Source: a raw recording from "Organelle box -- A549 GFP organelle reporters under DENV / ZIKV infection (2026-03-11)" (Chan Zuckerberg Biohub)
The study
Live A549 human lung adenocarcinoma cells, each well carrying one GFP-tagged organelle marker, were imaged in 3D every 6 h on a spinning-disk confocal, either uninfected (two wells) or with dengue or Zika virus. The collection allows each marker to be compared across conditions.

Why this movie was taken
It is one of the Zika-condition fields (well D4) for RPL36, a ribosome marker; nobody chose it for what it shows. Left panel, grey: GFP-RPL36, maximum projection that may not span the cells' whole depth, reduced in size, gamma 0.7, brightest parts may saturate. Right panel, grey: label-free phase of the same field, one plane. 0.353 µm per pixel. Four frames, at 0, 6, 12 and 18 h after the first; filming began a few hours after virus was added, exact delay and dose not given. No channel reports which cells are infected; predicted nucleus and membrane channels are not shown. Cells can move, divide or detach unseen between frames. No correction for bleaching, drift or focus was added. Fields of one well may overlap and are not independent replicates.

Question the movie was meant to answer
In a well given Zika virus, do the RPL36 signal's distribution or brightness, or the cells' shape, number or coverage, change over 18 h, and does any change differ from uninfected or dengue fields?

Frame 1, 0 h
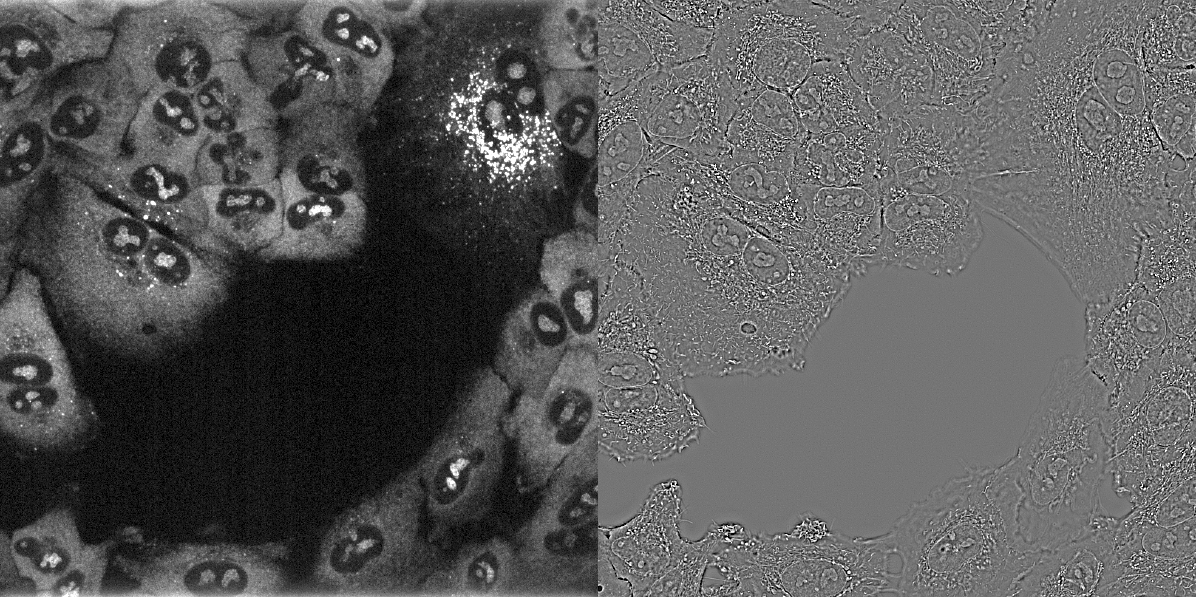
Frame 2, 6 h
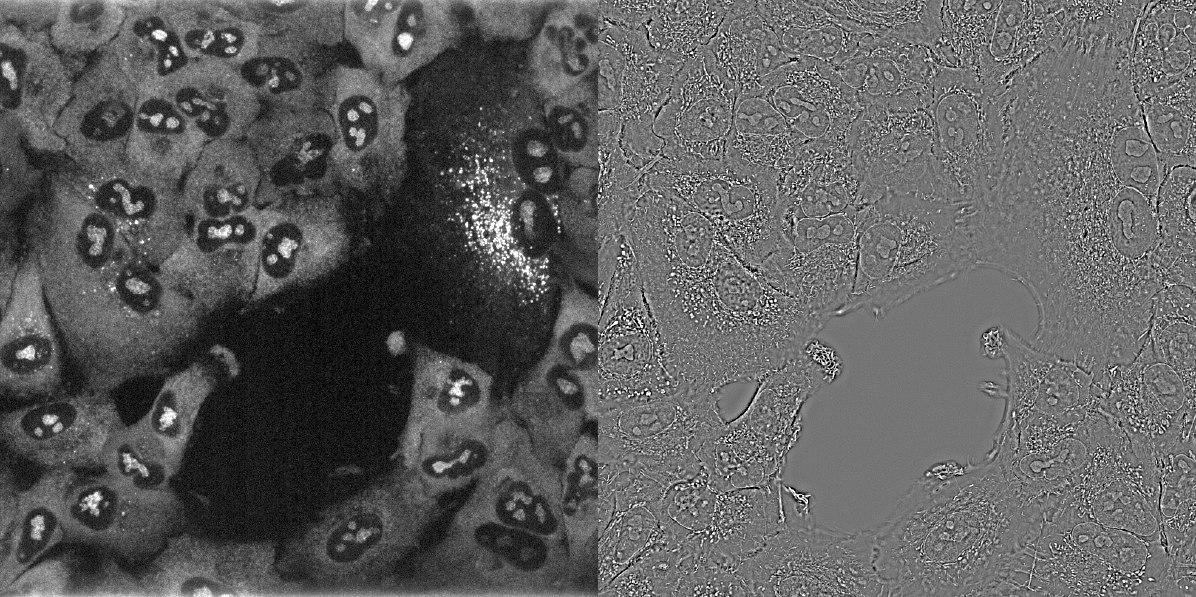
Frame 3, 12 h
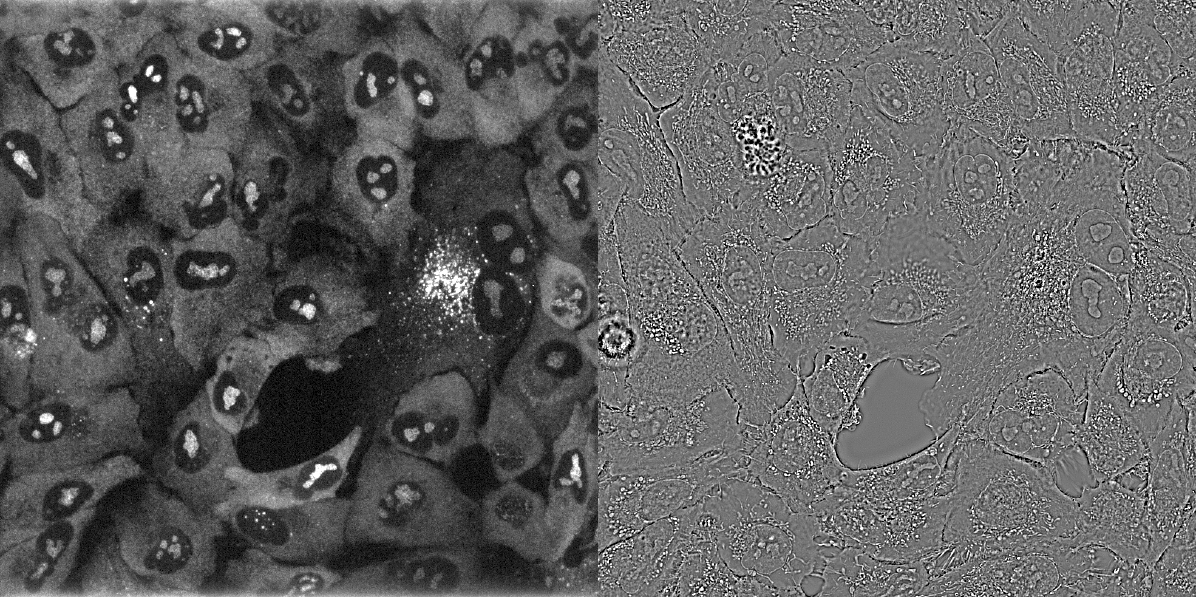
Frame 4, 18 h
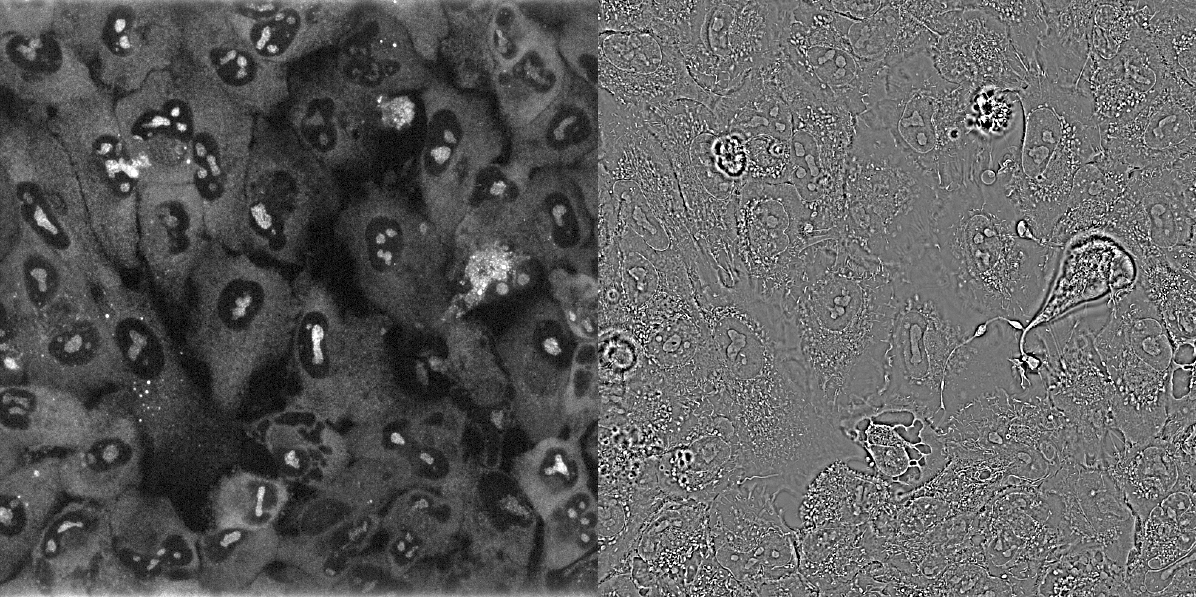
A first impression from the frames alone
Large RPL36-excluding vacuoles appear late while the nucleolus stays intact. At 18 h one cell has large ribosome-free compartments packed around its nucleus, separated by thin strands of cytoplasm, and a right-edge cell has two large ones. Only small vacuoles were seen in a nearby cell at 12 h, so vacuolation probably expands within one 6 h interval. The former-gap cell keeps a bright, compact nucleolus, so it shows no obvious nucleolar breakdown alongside the vacuolation. Zika-driven ER vacuolation before a paraptosis-like death is known in other cells (PMC6971992). Swollen endosomes or macropinosomes, or plain degeneration, would look the same here. Whether the 12 h and 18 h cells are the same is not established.

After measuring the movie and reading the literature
Giant ribosome-free compartments in Zika-exposed lung cells
Eighteen hours into filming, four lung cells in two fields of one Zika-exposed well, and none in three uninfected fields or one dengue field, held giant clear compartments without ribosome signal; this resembles damage already described for Zika in other cells, but whether these cells were infected was not tested.

Three tests this claim needs could not be run: a virus stain, a membrane-identity marker, and a second Zika well. The count comparison that was run is not significant (p = 0.12), and the main movie was chosen because it shows the effect. What follows is a real observation with an untested cause.

At 18 h, one cell at the site of the closed gap has a compact nucleated body surrounded by about seven to ten clear compartments, the largest about 67 µm2. Ribosome signal in them is about a third to a half of that cell's cytoplasm and close to its nucleoplasm, and phase draws the same outlines. A second cell at the right edge has two large compartments in bright cytoplasm. Projection tends to fill holes, so it is unlikely to have made these, but the data cannot tell a closed vacuole from a gap through or under a thin margin.

No cell with clustered giant compartments is present at 0, 6 or 12 h in this field; an isolated hole at 0 h and a few small holes at 12 h are. Expansion within one cell is not shown because no cell could be followed. The nucleolus of one cell is within the frame's GFP range: 69th percentile for area, 71st for brightness, though less distinct in phase.

A second field of the same well has two such cells at 18 h, one a foam of rounded holes. In all, 4 cells among about 124 nucleolar groups in two Zika fields, 0 of about 121 in three uninfected fields and 0 of 82 in one dengue field. One uninfected field matches the second Zika field in coverage (85 v 82%), but none matches the main field (92%). One dengue cell has many small holes. Shuffled phase sheets gave the same answer but were not blind.

Genuine vacuolation related to Zika is the best explanation, about 50%; swollen ER specifically, about 35%. Excluding a ribosome tag fits ER, endosomes and macropinosomes equally. Two of the four cells could instead be retracting cells, since hole signal equals that of adjacent thin area.

Zika vacuolation is already in print in other cells; the nearest paper opened is the review PMC6971992, with PMC9555206 and PMC7508361. Papers on Zika in A549 describe rounding and ER stress. What may be new is small: a possible A549 case seen with a ribosome tag. The primary paper could not be opened.

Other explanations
1. Macropinosome or endosome swelling (methuosis-like), virus-related or not, about 25%. For: large, variable, phase-clear compartments pressed together. Against: nothing specific; not tested. A LAMP1 well exists in the record but was not available.
2. Retraction or degeneration of an unwell cell, with gaps in or under its spread margin, about 25%. For: in the main former-gap cell and the ZIKV_3 lower-right cell a condensed body sits inside a thin outer border with strands; hole GFP equals the adjacent thin area. Against: rounded foam in the ZIKV_3 top-edge cell; enclosed holes in bright cytoplasm in the right-edge cell. May apply to 2 of the 4 cells.
3. Crowding, phototoxicity or medium exhaustion, about 15%. For: Zika fields are crowded at 18 h. Against: unf1_4 (85%) and DENV_8 (93%) have no giant compartments. Not excluded: no uninfected field reaches 92%.
4. Cell inside a cell (entosis), about 5%. For: compact nucleated body in a clear space. Against: many partitions; no crescent-shaped host nucleus seen.
5. Projection, focus or contrast artefact, under 3%: GFP and phase agree.
These can overlap with a viral cause and do not sum to 100%.

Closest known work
Nearest opened: PMC6971992 (passages read), a review: time-lapse and EM show extensive ER-derived vacuoles in Zika-infected cells ending in paraptosis-like death. Same: large clear compartments in Zika-exposed cells. Differs: A549 here, ribosome tag, no infection or ER marker.
Monel et al. 2017 (PMC5470047; attempted, NOT opened): the primary report, known here only through citing papers (HeLa, foreskin fibroblasts, astrocytes per PMC9555206).
PMC9555206 (passages read): vacuoles in 217 of 247 virion-positive neural progenitors (88%); far more frequent, and virus-positive.
PMC7508361 (passages read): vacuolation and caspase-independent death in myoblasts at 48 h.
PMC9431523 (passages read): Zika in A549; impedance falls from about 24 h with rounding; no vacuolation in the passages returned.
PMC8265652 (passages read): Zika in A549; ER stress; no visible death at 24 h; no vacuole passage returned.
Left as new: only giant compartments in Zika-exposed A549 seen with a ribosome tag, and a normal-range nucleolus in one such cell. None of the passages read describes these, but whole papers were not searched and the primary paper was not open.

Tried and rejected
Strict detector: found 1 object and missed the obvious main cell; zeros discarded. Relaxed detector: finds the known main cell and the ZIKV_3 foam, but 3 of 8 hits in main at 18 h look false, and it does not mark the large cavity of the ZIKV_3 lower-right cell; false or trivial hits also occur in earlier Zika frames, DENV_8 and unf2_6. Linking the 12 h small-hole cell to the 18 h cell: not resolvable at 6 h spacing. Tracing the ZIKV_3 lower-right cell: ordinary cells occupy that place at 0-12 h, identity not proven. Field overlap: peaks (0.47, 0.38) no higher than negative controls (0.50, 0.38); artificial overlap gave 0.98-0.99; small overlaps not excluded. First nucleolus measurement returned no target; redone. Unopened: ZIKV_5, ZIKV_6, DENV_3, unf2_1 (five-movie limit).

